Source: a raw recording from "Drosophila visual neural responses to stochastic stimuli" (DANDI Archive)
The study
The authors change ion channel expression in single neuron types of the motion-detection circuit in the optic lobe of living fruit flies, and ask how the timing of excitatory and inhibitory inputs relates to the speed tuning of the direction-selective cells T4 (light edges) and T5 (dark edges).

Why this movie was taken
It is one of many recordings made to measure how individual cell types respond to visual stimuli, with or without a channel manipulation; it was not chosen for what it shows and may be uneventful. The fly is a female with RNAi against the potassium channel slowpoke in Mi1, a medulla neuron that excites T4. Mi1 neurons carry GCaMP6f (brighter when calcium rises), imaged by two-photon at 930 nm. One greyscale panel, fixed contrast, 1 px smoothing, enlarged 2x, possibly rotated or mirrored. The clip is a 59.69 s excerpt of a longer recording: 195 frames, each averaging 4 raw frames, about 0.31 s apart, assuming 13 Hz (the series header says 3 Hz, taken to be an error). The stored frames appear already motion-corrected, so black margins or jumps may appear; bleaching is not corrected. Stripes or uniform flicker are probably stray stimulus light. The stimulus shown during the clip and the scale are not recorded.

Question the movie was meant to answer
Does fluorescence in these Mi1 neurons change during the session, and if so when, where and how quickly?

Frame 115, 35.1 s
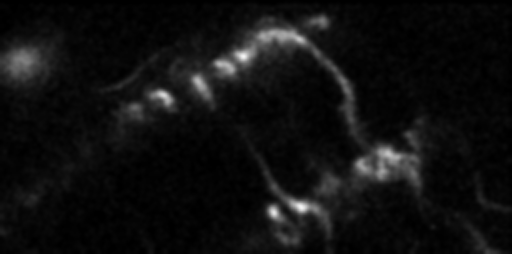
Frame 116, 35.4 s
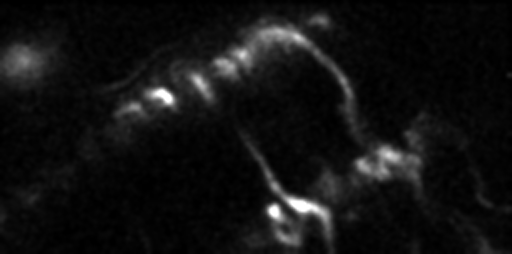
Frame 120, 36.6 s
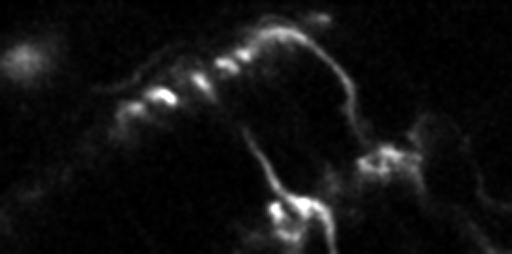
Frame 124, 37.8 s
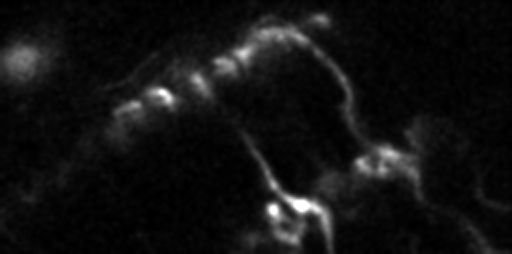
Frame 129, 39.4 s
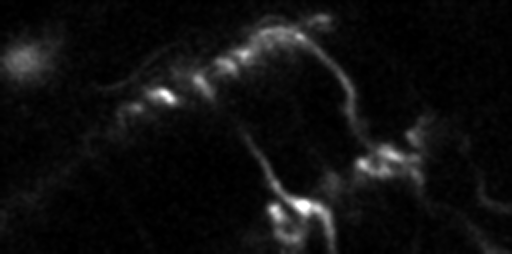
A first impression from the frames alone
The large single-column event ends before any stray display light appears, so it may be spontaneous. Frames: the striped background lifts only at about 54.2 s, after the event at 34.5-48.6 s is over, and no similar lift accompanies the event. When the stripes appear, this column stays near its low level. Inference: if the stripes report the display, the event may have occurred with the display dark or unchanging, and the column switched on without visible light but did not switch on with it. That would point to an internally generated or network-driven state. A dim or local stimulus might leak no visible stripes.

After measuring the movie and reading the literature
The display was not dark during the event
A fly visual neuron that seemed to switch on in darkness did so while faint display light, invisible at the movie's contrast, was rising and falling on a schedule shared with a second fly, so it cannot be called spontaneous, although why it stayed bright for about 10 seconds remains open.

Mi1 neurons signal light increments, so a column that switches on in darkness would be notable. The first reader took the display as dark because no stripes showed until about 54 s. That cannot be held, though the stimulus itself was never stored and the source paper could not be opened.

The event is real: one column rises fivefold, peaks at 35.7 s and half-falls at 45.5 s. The bright striped step comes later and the column ignores it. But the signal-free background shows 8 lifts before that step, each 12-22 noise SD and only 15-28% of the step. The movie's fixed contrast hid them; the display scaling, not the fly, produced the apparent darkness. Averaging four raw frames cannot create lifts seconds long, and the excerpt hides how the column's earlier high state began.

A second fly with para RNAi, recorded over the same raw frames, shows background rises at 8 of 8 of those times in pixels far from its neurons (r = 0.77 at zero lag, at most 0.42 elsewhere). Its Mi1 cells fire on 6 of 6 passes, in at least 362 of 406 active blocks; 4 of the 6 sweep clearly across the columns in alternating directions. A moving bright bar is the simplest reading, but is inferred. Another slo fly shares only the late step; its earlier lifts are unclear (r = 0.25).

The main movie follows the same passes. Its structures outside the column are time-locked to them even with the event masked and motion removed (top 1.1% of shifts). The column exceeds its quiet maximum on 4 of 6 passes, hugely on one. So a visual trigger is likely (about 0.7) but rests on one event.

Several results go against it. Six of 17 structures show no pass response. Only 1 of 6 passes was strongly effective. A small image shift accompanies the onset, so movement or arousal remains possible, and I no longer count the single-frame rises in two distant structures. Stripes were not resolved in the lifts.

The duration is unexplained. The para population lasts 0.9 s at half height, this column about 10 s. The nearest paper I opened (PMC13211874) shows Mi1 plateaus during continuing light, not after a passing feature. However, sharp-onset signals of 5 s or more also appear in a control fly and another slo fly at other session times, so long signals are not special to this movie and slo loss is not shown to matter.

Conclusion: 'switched on without light' is an artefact of display contrast; the long signal is a single unexplained case.

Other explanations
1. Spontaneous or state-driven event coinciding with a pass (0.25). For: 1 large response in 6 passes, 10 s duration against 0.9 s in the para population, and a high state already decaying at clip start. By my estimate a random onset falls near some pass about a quarter of the time. Against: smaller pass-timed responses in the same column (4 of 6 in all), and M1_a rising within one frame (35.69 against 35.38 s).
2. Display dark or unchanging (below 0.03). Against: 8 of 8 lifts shared with the para fly.
3. Lifts are scattered fluorescence (0.03). For: stripes not resolved; simple peak-finding on the para background found only 5 of the 8, near 4.9, 13.2, 23.4, 36.9 and 44.3 s, some beside its neural peaks. Against: 8 of 8 survive regression in far pixels.
4. Motion or focus (0.05 for the event; more for small co-onsets). A 1.5-1.9 px x-shift occurs at 35.1-36.0 s, exactly with the single-frame rises in arch and M1_d, which I therefore no longer count as co-onsets. 14 frame steps exceed 1.5 px over the clip; the second largest (2.75) is at 36.3 s, after onset. Structures dim after about 30 s (term2 2389 to 1181): bleaching, focus or calcium.
5. slo loss prolonging calcium (0.1 as contributor): untestable here; signals of 5 s or more also occur in the control fly.

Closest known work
Nearest: PMC13211874 (opened, passages read). Same: GCaMP6f in Mi1, two-photon; light onset gives a transient then a plateau, ending at light off; silencing C2 enlarges the peak and makes it decline slowly. Differs: no slo RNAi; the plateau accompanies continuing full-field light. What is left as new is only a 10 s signal in one column outlasting a passing feature, seen once.
PMC6823504 (opened, passages read): Mi1 voltage imaging at about 13 Hz with full-field stimuli on a panoramic screen. Same cell and method; no such event in the passages read.
PMC3012687 (title and opening only): intrinsic activity in the fly brain; a lead for the spontaneous rival.

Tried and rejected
Row-stripe matching of lifts to step: r = 0.22, not evidence. Per-structure correlation in a wide lag window: p floor 0.074, uninformative. Time-mirror symmetry of the background, used in my first version, is dropped: many centres score high (90th percentile 0.85). Arch and M1_d co-onsets dropped: they coincide with an image shift. Shared-window comparison with rec_15982223: r = 0.25, so only its step time is used. Statement that the other movies were not searched for plateaus is replaced by the search in a check. In that search 'sharp-onset, 5 s or more' depends on stimulus, so it limits novelty rather than explaining the event. One script failed on an edge window and was rerun.

